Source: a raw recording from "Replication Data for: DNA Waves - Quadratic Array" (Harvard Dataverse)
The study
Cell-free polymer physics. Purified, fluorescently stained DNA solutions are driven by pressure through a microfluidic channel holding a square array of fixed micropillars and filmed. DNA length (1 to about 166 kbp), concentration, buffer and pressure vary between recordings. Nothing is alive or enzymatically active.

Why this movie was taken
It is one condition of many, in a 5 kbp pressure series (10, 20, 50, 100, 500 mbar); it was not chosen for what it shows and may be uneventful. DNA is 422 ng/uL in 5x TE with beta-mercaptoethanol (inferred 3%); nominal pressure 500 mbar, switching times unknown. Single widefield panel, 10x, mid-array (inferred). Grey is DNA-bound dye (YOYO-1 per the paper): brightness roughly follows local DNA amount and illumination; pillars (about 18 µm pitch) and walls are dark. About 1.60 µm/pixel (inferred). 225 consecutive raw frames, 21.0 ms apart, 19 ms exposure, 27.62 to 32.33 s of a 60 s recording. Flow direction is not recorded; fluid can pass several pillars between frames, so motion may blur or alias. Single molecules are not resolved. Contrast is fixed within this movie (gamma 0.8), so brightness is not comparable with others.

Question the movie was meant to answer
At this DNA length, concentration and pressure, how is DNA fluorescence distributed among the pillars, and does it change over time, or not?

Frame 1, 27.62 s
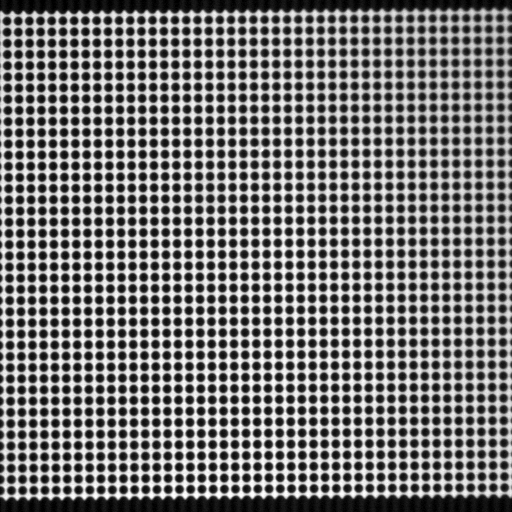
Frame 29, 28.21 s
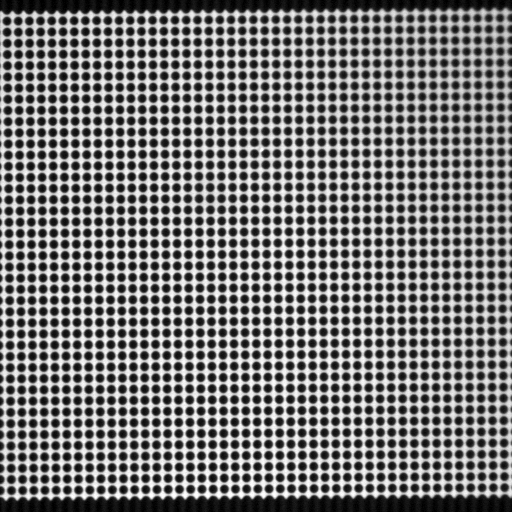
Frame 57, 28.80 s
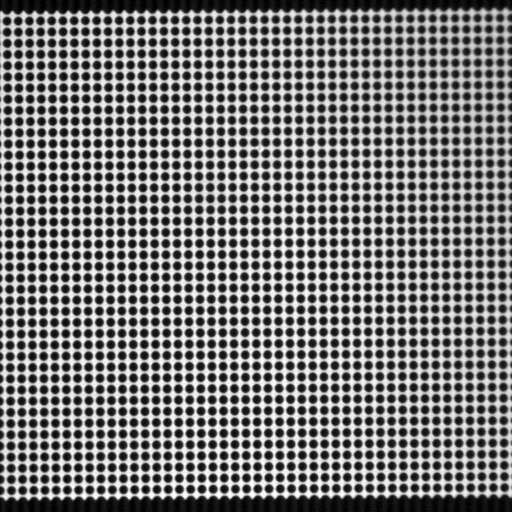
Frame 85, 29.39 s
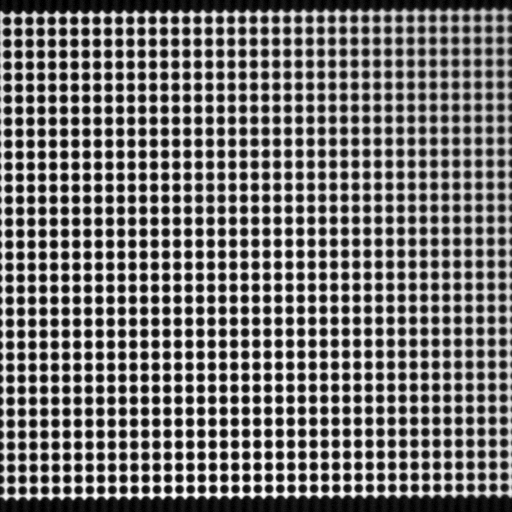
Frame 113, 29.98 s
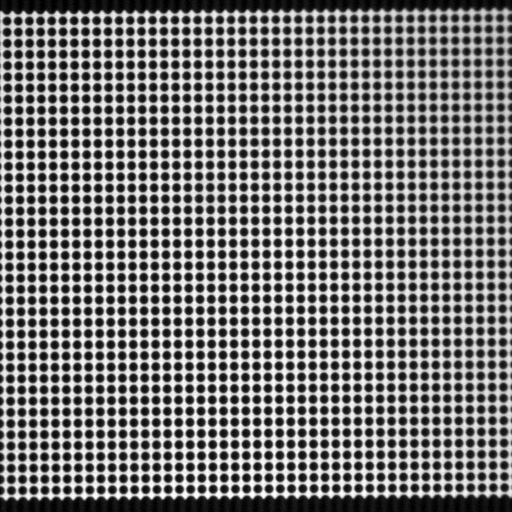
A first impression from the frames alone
Short DNA at the highest pressure shows steady extra YOYO-1 signal in sheltered gaps, the reverse of the lower-pressure recordings. The notes measure sheltered gaps about 10% brighter than lane throats, constant over 4.7 s; the contact sheets are too coarse to remeasure this but show no change. The notes also report gaps 4 to 10% dimmer in the same solution at 10 to 100 mbar. A purely carried, evenly mixed solute cannot separate in incompressible flow, so a real DNA excess would need chains to cross streamlines, for example by stress-driven migration into slow zones. Aligned chains dimming the throats, flow-deformed pillars, or a focus or alignment change between recordings could also reverse the sign. The proposed explanations differ in timescale: alignment should follow a pressure switch within milliseconds, whereas filling a slow gap by diffusion or weak migration should take much longer, perhaps seconds.

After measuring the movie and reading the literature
Sheltered gaps flip from dim to bright
When short DNA is pushed through a grid of pillars, the sheltered spots between successive pillars are dimmer than the fast-flow throats at 10-100 mbar, but in the single 500 mbar recording they are steadily about 10% brighter, for reasons not yet settled.

No polarised images, raw counts, dye-only control, 500 mbar replicate or pressure step was available, so what the extra light means is untested.

The reader's observation is real. At 500 mbar the sheltered gap outshines the lane throat in 1,720 of 1,724 cells; at 10-100 mbar it does so in at most 7. The median ratio is 1.10 at 500 mbar against 0.96 to 0.89 below, and is steady over 4.7 s. This is one recording against four.

The change follows the flow. Dividing 500 by 100 mbar leaves whole lanes dim and gaps bright. Lane texture moves right to left, about 1 mm/s at 100 mbar and roughly 5.6 mm/s at 500 mbar, the latter from a weak correlation. One-axis blur does not reproduce it; bleaching across the field is under 1%. Pair-averaging differs between the movies but cannot move a time-mean ratio.

One obstruction gives a local test. Gaps beside it, where fluid should be diverted sideways, read 1.00, 1.02, 1.04 and 1.06 of sheltered gaps in the same rows from 10 to 100 mbar, and 0.92 at 500 mbar. At 50, 100 and 500 mbar none of about 1,180 placebo positions is as extreme; at 10 and 20 mbar the contrast is not significant. So sheltering goes with less signal at 50-100 mbar and more at 500 mbar. Uniform swelling, focus or lamp changes do not predict that. Against a simple story, the footprint widens from about two rows to eight, and a bright body is visible there only at 500 mbar, so the obstruction may have changed.

On a shot-noise scale lanes fall about 9%, gaps rise about 11%, and the total falls 2%. Dye on aligned DNA should look dimmer from above, which suits the lanes, and would also dim flushed gaps; the obstruction therefore cannot tell alignment from accumulation. Only the absolute gap rise argues for real DNA gain, and a 10% scale error or swelling plus a smaller error would remove it. I put the gain at even odds.

The nearest opened paper, on lambda DNA in the same kind of array, reports cyclic accumulation in gap vortices and flow-dependent polarisation, but dark gaps between pillars at high flow; its companion reports depleted dead zones at low flow. What remains new is a steady, wave-free reversal in 5 kbp DNA, in one recording. The source paper itself could not be opened, so it may already show this.

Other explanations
1. Alignment only (about 0.35). FOR: lane-shaped dimming; 9-18% fits a rough 30% limit for dipoles perpendicular to aligned DNA (my estimate); flushed gaps at 500 mbar are dim. AGAINST: no absolute gap rise is expected; needs about a 10% scale error against about 1% internal consistency.
2. Pillar or channel swelling (alone under 0.03; as a contributor of 2-6%, likely). FOR: all sites rise 0.3-0.7% from 50 to 100 mbar, which extrapolates to about 4%. AGAINST: brightens lanes too.
3. Focus or astigmatic blur (about 0.07). FOR: 10 to 20 mbar shows a ring-like focus change, 20 to 50 mbar a partly similar one; edge slope at 500 mbar rises along and falls slightly across the flow, as astigmatism would also do. AGAINST: one-axis blur giving gap 1.12 makes throats 0.53 (observed 0.90) and junctions 0.96 (observed 0.91); cannot act locally at the obstruction. Combined sharpening in x and blur in y was not simulated.
4. Bleaching (under 0.03): junction change across the field at 10 mbar under 1%.
5. Display scaling, saturation, drift (under 0.02): the ratio is scale-free.
PROCESSING: the 10-100 mbar movies average frame pairs and the 500 mbar movie does not. Averaging lowers noise but leaves a time-mean spatial ratio unchanged; emulation changed the noise slope only 0.6%. Gamma was undone. Single-panel widefield sums the full depth, so depth redistribution cannot be separated from amount. A 4.7 s excerpt cannot show onset. These cannot create the sign change, but they limit its meaning.

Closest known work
NEAREST: PMC10893274 (opened). SAME: quadratic array with about 7 um radius and 4 um gaps, 5x TE, YOYO-1, 400 ug/mL; DNA accumulates and sheds cyclically in two vortices in the gaps between pillars along the flow; polarisation near zero at low flow, larger at high flow. DIFFERS: lambda DNA, unsteady, and it describes those gaps as dark, DNA-poor regions at high flow.
PMC10603618 (opened). SAME: depleted dead zones first, then vortices with DNA accumulating as waves pass. DIFFERS: lambda DNA, triangular pillars, waves.
PMC6473764 (opened). SAME: modelled stress-driven migration raises polymer concentration in recirculation zones. DIFFERS: simulated 4:1 contraction.
PMC9611613 (opened): same group; returned passages say nothing on gap contrast.
LEFT AS NEW: a steady, wave-free reversal of gap contrast in 5 kbp DNA, in one recording.

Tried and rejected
First lattice script gave no output, rewritten; a check crashed, fixed. One-axis blur rejected.
MEASUREMENTS THAT WENT AGAINST THE READING: the local contrast is absent at 10 mbar and not significant at 20, so dead-zone depletion is claimed only for 50-100 mbar; gap/throat does not change from 50 to 100 mbar; the obstruction footprint widens at 500 mbar. Dividing 500 by 100 mbar exaggerated the flushed-gap contrast because those gaps are brighter at 100 mbar. Outside-channel background is 7-9% higher at 500 than at 100 mbar on the shot-noise scale, only about 6 counts, and was treated as an offset difference without proof. A 2% left-right trend in the 500/100 lane ratio is unexplained.
NOT USED: the throat at x 254, y 148 (1.19 of its 100 mbar value), already abnormal (0.89-0.91 of its row) at lower pressure and next to the bright body. The excess is centred in the gap to 0.01 pitch although its ratio peaks slightly downstream. Gap variance exceeds throat variance by 2-3% at 500 mbar and 4-6% at 100 mbar, so it shows no extra fluctuation.

